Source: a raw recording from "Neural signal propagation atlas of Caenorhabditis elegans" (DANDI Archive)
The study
The authors activate single head neurons of immobilized, awake C. elegans, one at a time, with a cell-sized two-photon spot while imaging calcium across the head. They ask how activity propagates from each neuron to the others and how this compares with the anatomical wiring.

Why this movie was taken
It is a 59 s excerpt of one of many long recordings (113 wild-type-background animals, up to 40 min, a pulse about every 30 s), not chosen for what it shows. Young adult, strain AML462, with nuclear GCaMP6s (brighter = more calcium) and the light-activated actuator GUR-3/PRDX-2 throughout the neurons. Small spots are neuronal nuclei. Left: fluorescence. Right: dF/F against the first 7 s (orange up, blue down, saturating at ±100%, each frame averaged with the one before). Pulses: aimed at OLQVR, 7.7 to 8.2 s; at AVEL, 38.5 to 39.0 s. A drawn ring marks the aim from 3 s before a pulse, red during it. Each frame is a maximum projection of about 25 planes, 2 volumes/s, so depth is lost. No motion or bleaching correction: movement gives paired orange and blue edges, and a flash only during a pulse may be laser artefact. Scale not recorded; the picture may be rotated or mirrored.

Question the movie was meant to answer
Does calcium change in the targeted neuron or in others after each pulse, where, when and in which direction?

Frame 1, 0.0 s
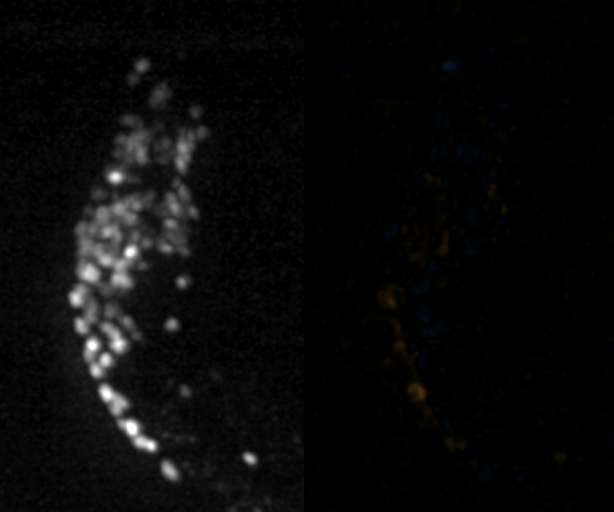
This is the worm's head nervous system at rest, before any stimulation. Each spot is a neuronal nucleus, whose GCaMP6s signal reports calcium entering that cell as it depolarizes, slowed somewhat by spread into the nucleus. The nuclei pack into ganglia around the pharynx and nerve ring, where their unlabelled neurites meet at chemical synapses and gap junctions; neuropeptides can also carry signals outside the wiring. The sparse nuclei at the narrow end probably lie toward the nose, and the file trailing from the opposite end is probably the retrovesicular ganglion leading into the ventral cord.

The experiment will drive OLQVR, a ciliated mechanosensory neuron of the nose, and later AVEL, a premotor interneuron linked to backward movement. Light acting through GUR-3/PRDX-2 should depolarize the target, and the question is which partners follow.

For now most nuclei sit near baseline. Several in the presumed ventral file and one large spot ahead of it are slightly above their 7 s average, while one near the nose is slightly below. That could be ongoing activity in an awake animal, but early bleaching or slight motion could do the same. Raw brightness differs widely between nuclei, probably partly through reporter expression, so it does not rank their activity.

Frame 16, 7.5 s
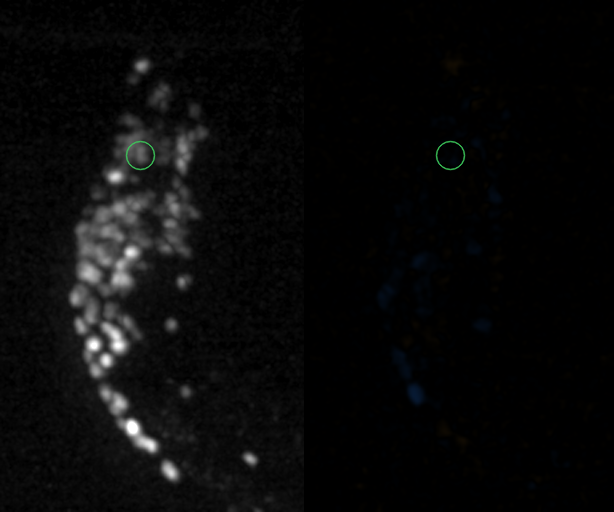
The head network is still unstimulated, and a few neurons drift on their own. Calcium falls in a subset of the presumed ventral file and in the large cell ahead of it. Most go from slightly above their 7 s average to slightly below, but the nucleus leading the file drops much further, from about 30% above to about 30% below, and visibly dims. Brighter nuclei farther along hold nearly steady, and a nose nucleus drifts the opposite way. Uniform bleaching therefore cannot explain it all, though cell-dependent bleaching or slight focus change still could.

If real, the shared decline probably reflects motor or premotor cells easing out of a weakly active state. In other recordings of immobilized worms, such cells fluctuate together over seconds to tens of seconds without a stimulus.

OLQVR's aim point lies in the anterior cluster, where nose sensory neurons sit, and calcium there stays near baseline just before the pulse. Any later fall in the ventral cells must be judged against this existing downward trend.

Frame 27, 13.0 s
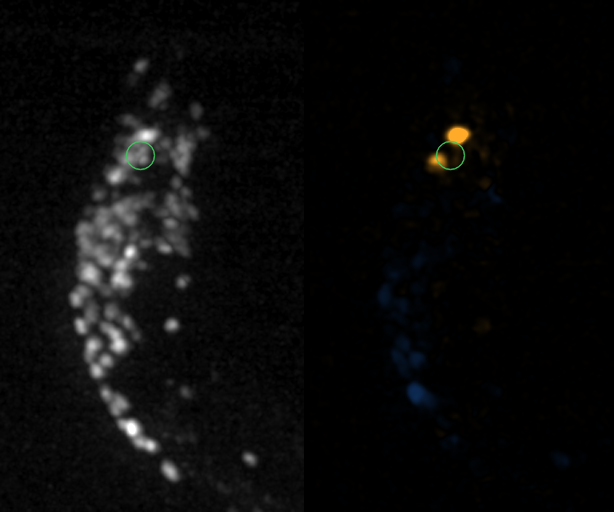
Calcium rises strongly in two neurons of the anterior cluster after the OLQVR pulse, while the nucleus at the aim point barely changes. The first, just noseward of the target, begins rising about 1 s after the light ends, doubles by about 10.5 s and reaches roughly five times its baseline by 13 s. The second, flanking the target on the other side, follows between 1 and 2 s later, has more than doubled by 12.5 s and is still climbing. Neither has a matching negative edge, so movement is unlikely, and both outlast the brief haze around the pulse.

The slow, staggered growth suits GUR-3/PRDX-2 depolarization followed by gradual calcium build-up and recruitment through synapses or gap junctions. The flash during the pulse is brightest inside the ring, so a sideways miss onto the first cell is unlikely. It could still be a neighbour caught by the edge of the spot or by light at another depth, or OLQVR misplaced by the aim; spontaneous activity also remains possible.

The ventral decline deepens and now includes brighter nuclei that had held steady. Having begun before the pulse, it cannot be credited to OLQVR.

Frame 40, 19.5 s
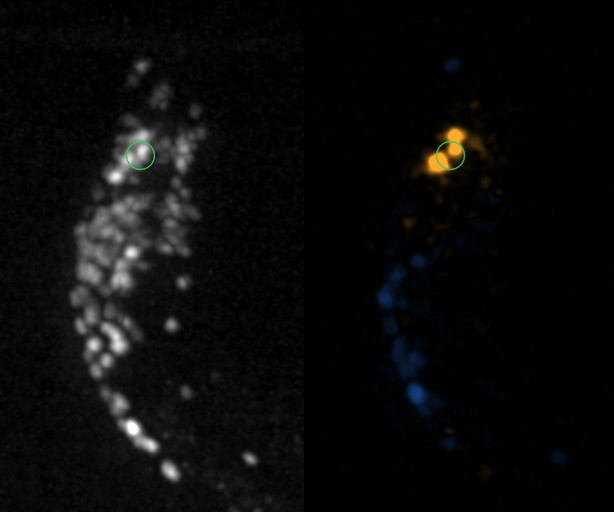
Activity in the anterior cluster spreads to a third neuron while the first begins to recover. A nucleus inside the aim ring, next to the first responder, starts rising by about 15 s, doubles by about 16 to 17 s and exceeds three times its baseline by 19.5 s. The second responder reaches more than four times baseline by about 17 s and stays high. The first nucleus has dimmed from its peak at 13 to 15 s, though it remains well above baseline. Surrounding nuclei hold their positions, so these are probably separate cells with staggered calcium rises. Farther back, a mid-head nucleus has been climbing since about 13 s and is now about 60% above baseline.

The third cell lies where the light fell, so it is a plausible OLQVR, but a lag of roughly 7 s is long for direct drive. Delayed recruitment or spontaneous activity is also possible. In other work, OLQ neurons join a gap-junction network through the interneuron RIH, which also couples to FLP, CEP and ADF neurons [PMC3145979]. That is one possible route, but no cell here identifies it.

The decline also deepens in mid-head nuclei and now in a nose nucleus. Inhibition is possible, but the earlier downward drift could explain part of it.

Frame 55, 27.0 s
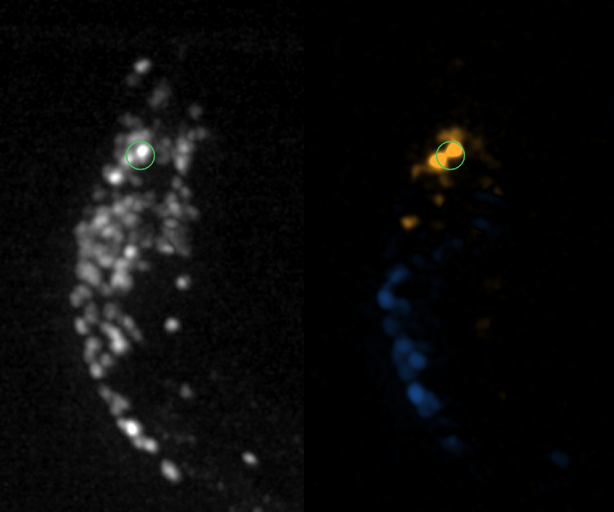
Activity within the anterior cluster shifts from the first responder to the third cell. The first neuron falls to half its peak rise by about 21.5 s and is less than twice baseline by 27 s, as expected once drive ends and calcium is cleared. The third is now the cluster's brightest nucleus, at least four times its baseline from about 21 s; it is at the display limit, so further growth would be hidden. The second stays high but has been easing. Strong activity almost 20 s after a half-second pulse implies continuing input, slow intrinsic excitation or spontaneous activity, rather than a brief direct effect of light. In other work, the OLQ-coupled interneuron RIH can stay active for up to 25 s after a nose touch [PMC3145979], so prolonged responses are known in this circuit.

Farther back, the mid-head nucleus about doubles and levels off by about 24 s, with weaker rises in two cells between it and the cluster. Its climb began before the third cell's and well before these weaker ones, about 5 s after the light, but the link to OLQVR remains uncertain.

The nose nucleus returns from below baseline to about its starting level, and one mid-head nucleus regains about half its loss. Bleaching would not reverse like this, so their dips were probably physiological or due to focus. Most ventral cells are still falling, while the rearmost of the file are unchanged.

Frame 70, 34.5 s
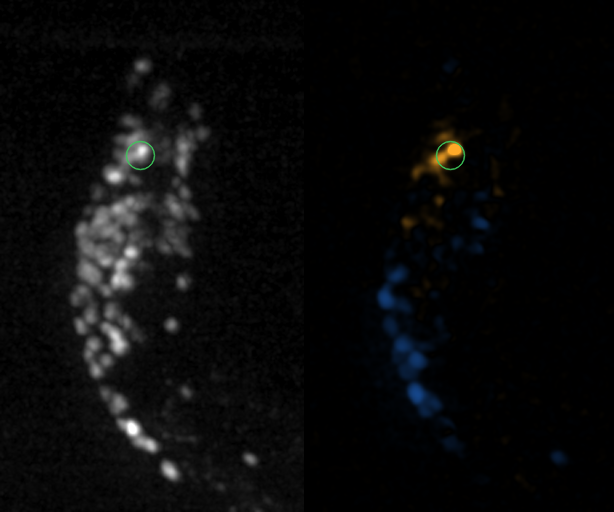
The two early responders are winding down while the third cell persists. The second loses much of its calcium rise, falling from nearly four times baseline at 27 s to a little over twice by 34.5 s. The first loses most of what remained. The third stays near four times its baseline; a brief dip at 34.5 s is no clear decline. Decay over many seconds, slower than GCaMP6s alone usually imposes, suggests that excitation or calcium clearance is tapering gradually in the early cells, with nuclear calcium lagging behind.

The mid-head nucleus that rose earlier now weakens too, from nearly double to about 60% above baseline, consistent with shared fading input, though coincidence remains possible.

The ventral cells diverge. The one leading the file has settled about 70% below its starting level, but several ahead of it are still falling, while the rearmost nuclei of the file have hardly changed. Steady uniform bleaching would not spare those, so a cell-specific drop in activity fits better. A mid-head nucleus on the opposite side also falls steadily, to about half its starting level; tissue shift is too small to account for this, although focus might contribute. AVEL's pulse will therefore arrive before the network has fully returned to baseline.

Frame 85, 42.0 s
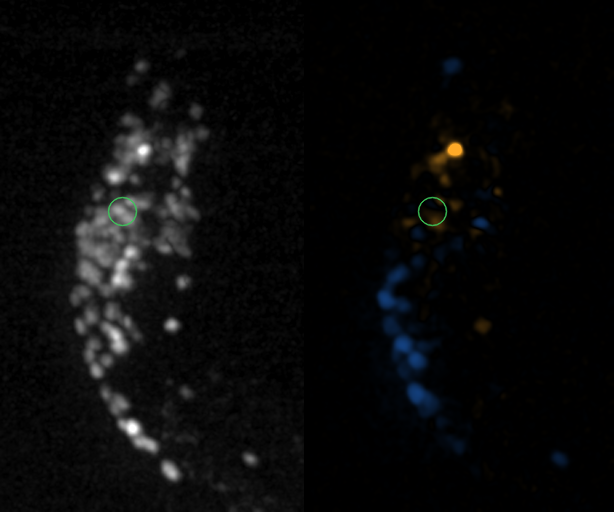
AVEL has now been pulsed, and calcium at its site is just starting to rise. The flash during the pulse is brightest inside the ring. Calcium there is unchanged for about 2 s after the light, then creeps up from about 41 s. By 42 s it is some 20% above baseline at the centre and 40 to 50% on one side, and a nucleus just beside the ring is up by about half. Small paired gains and losses nearby suggest slight tissue shift, which may add to this. The lag resembles that of the anterior responders after the first pulse, but some 10 to 20% was already present on that side before the light.

The presumed ventral cells stay low, and some still fall. AVE normally excites A-type motor neurons for backward movement, so there is no sign yet that this pathway has been engaged.

The third anterior cell stays far above twice its baseline with a compact, bright nucleus while the first and second responders keep fading, so its sustained activity probably reflects its own input or excitability. The nose nucleus and a mid-head nucleus that had recovered earlier dip again. The nose dip began about 4 s before the pulse, so AVEL did not initiate it.

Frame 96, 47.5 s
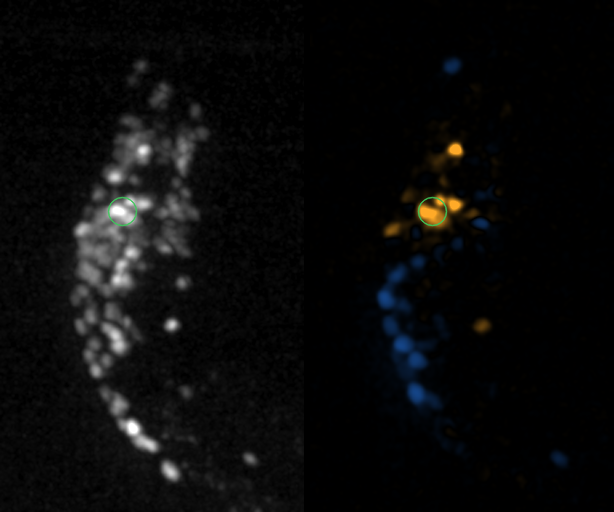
AVEL's site is now responding, and calcium in the targeted nucleus climbs along with that of close neighbours. The signal inside the ring grows steadily from about 43 s, doubles by about 46 s and reaches nearly two and a half times baseline by 47.5 s, when the nucleus is plainly brighter and begins to reach the display limit. A nucleus just beside the ring rises with it, slightly ahead in relative terms, to about three times baseline. Another on the outer flank of the head brightens mainly in the last 2 s, and two nuclei noseward of the ring are up by more than half.

A climb that continues more than 8 s after a half-second pulse suggests slow GUR-3/PRDX-2 drive, perhaps amplified by mutual excitation. In other work AVE is active together with AVA, RIM and other reversal neurons, so these cells could be such partners, but they are not identified. A spontaneous switch into that state remains possible.

The presumed ventral cells stay mostly low, and several keep falling, with slight recovery in the rear of the group, so motor output is still not evident. The third anterior cell now weakens.

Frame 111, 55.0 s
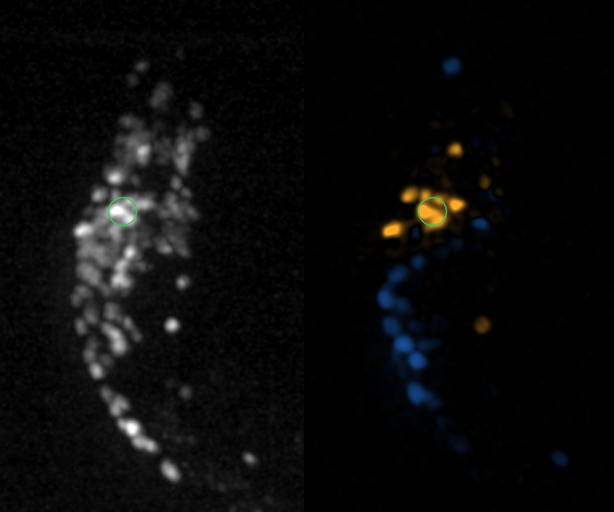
Activity around AVEL's site has become sustained and is recruiting more cells. Calcium in the targeted nucleus stays above twice baseline 16 s after the light, with its steep climb apparently over, although display saturation could hide further growth. The outer-flank nucleus builds from a modest rise to a similar level by 52.5 to 55 s and visibly brightens. Two nuclei noseward of the ring strengthen throughout, from somewhat above baseline at 47.5 s to more than two and a half times it by 55 s. These staggered rises without strong matching losses suggest separate neurons, probably held up by recurrent synaptic or gap-junction excitation. A coincidental spontaneous state remains possible.

The presumed ventral cells stay low, and the lowest reach about a quarter of their starting level, although the slight rear recovery noted earlier persists. If AVEL is driving a reversal-like state, its motor side is not apparent here; some of these cells may instead be forward motor neurons, but their decline predates both pulses.

The third anterior cell keeps fading, so its activity is not sustained by this newer ensemble.

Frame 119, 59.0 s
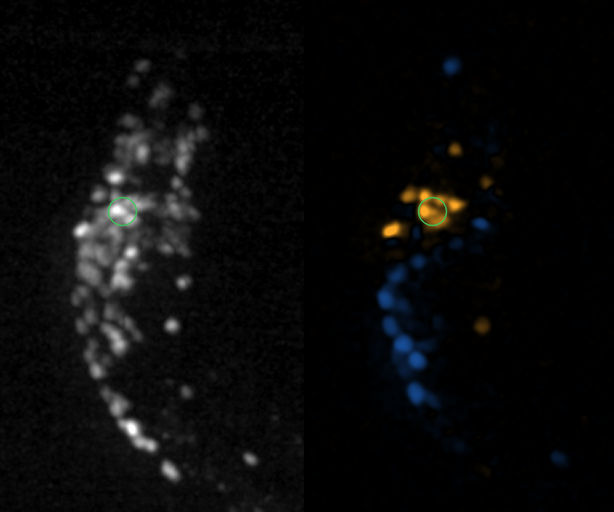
AVEL's ensemble has begun to relax, but its members no longer move together. Calcium at the targeted site falls gradually, most clearly after about 57 s: its strong signal shrinks to one side of the ring and the nucleus dims, though it stays about twice baseline or higher some 20 s after the light. The outer-flank cell peaks at about 57 s and stays near that level. A small nucleus at the ring's noseward edge strengthens until about 57 s, to roughly three and a half times its baseline, and largely holds. Its flanking neighbour keeps its level and slips only in the last second.

This divergence suggests that excitation is fading unevenly, or that cells clear calcium at different rates. It argues against a single focus change, although crowded nuclei could share signal in the projection.

The presumed ventral and nose cells stay low, and the third anterior cell fades further. The movie therefore shows slow, mainly local rises after both pulses, with no clear downstream motor activation. One trial each cannot separate evoked propagation from spontaneous activity.

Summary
Head neurons signal through synapses, gap junctions and neuropeptides, and nuclear GCaMP6s reports the resulting calcium with some lag. Before any stimulus, calcium was already drifting down in some presumed ventral cells. After the OLQVR pulse (7.7 to 8.2 s), a neuron just noseward of the aim began rising about 1 s after the light and reached about five times baseline by 13 s; a flanking neuron followed between 1 and 2 s later. A mid-head nucleus began near 13 s, and a third anterior neuron, inside the ring, by about 15 s. The first fell to half its peak rise by 21.5 s and the second by 31 s, while the third stayed near four times baseline until about 40 s. After the AVEL pulse (38.5 to 39.0 s), the targeted site began rising near 41 s and exceeded twice baseline by about 46 s, with close neighbours. An outer-flank cell reached a similar level by 52.5 to 55 s. The site was relaxing by 59 s while the outer-flank cell stayed high. Most ventral cells stayed low or kept falling. Slow drive, mutual excitation and gradual calcium clearance could probably explain the rises.

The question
Partly. After OLQVR's pulse, calcium rose in two neurons beside the aim point (13.0 s), then in a third inside the ring (19.5 to 34.5 s), with a weaker rise in mid-head. The pulse's flash fell inside the ring, so the third cell is the best placed to be OLQVR but the slowest of the three; which one is OLQVR remains unclear. After AVEL's pulse, calcium rose at the target and in nearby nuclei, faintly by 42.0 s and clearly by 47.5 s, and the outer-flank cell persisted to the end (59.0 s). The ventral decreases began before either pulse, so they cannot be attributed to stimulation. Timing and place favour local responses, especially for the first anterior cell. However, with one trial per target and uncertain cell identities, the movie cannot separate direct activation, propagation and spontaneous activity.

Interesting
1. The third anterior neuron lay where the light fell, yet started about 7 s after it and outlasted both earlier responders. It may be OLQVR responding slowly, or a cell that integrates slow input, perhaps peptidergic, or sustains itself. Confidence is high for the sequence and low for the cause. Repeated and sham pulses, NeuroPAL identification, and *unc-31* mutants (impaired dense-core vesicle release) would test this.

2. AVEL's neighbourhood ramped slowly, then its members diverged: the targeted site faded while the outer-flank cell and a noseward neighbour stayed high. This could be a recurrently excited ensemble whose cells leave at different rates. Confidence is moderate, because crowded nuclei share signal in projection and the brightest reach the display limit. Volumetric tracking, and silencing the outer-flank cell or removing innexins, would test it.

3. Many presumed ventral cells fell, at different rates and from before the first pulse, some to about a quarter of their starting level, and none clearly rose with AVEL. The rearmost nuclei of the same file hardly changed, so uniform bleaching cannot explain it. They may be in a low-activity motor state, possibly including forward motor neurons. Confidence is high for the decline and low for the state, since focus or cell-dependent bleaching may contribute. A calcium-insensitive reference fluorophore, longer unstimulated recordings and identified motor neurons would separate these.

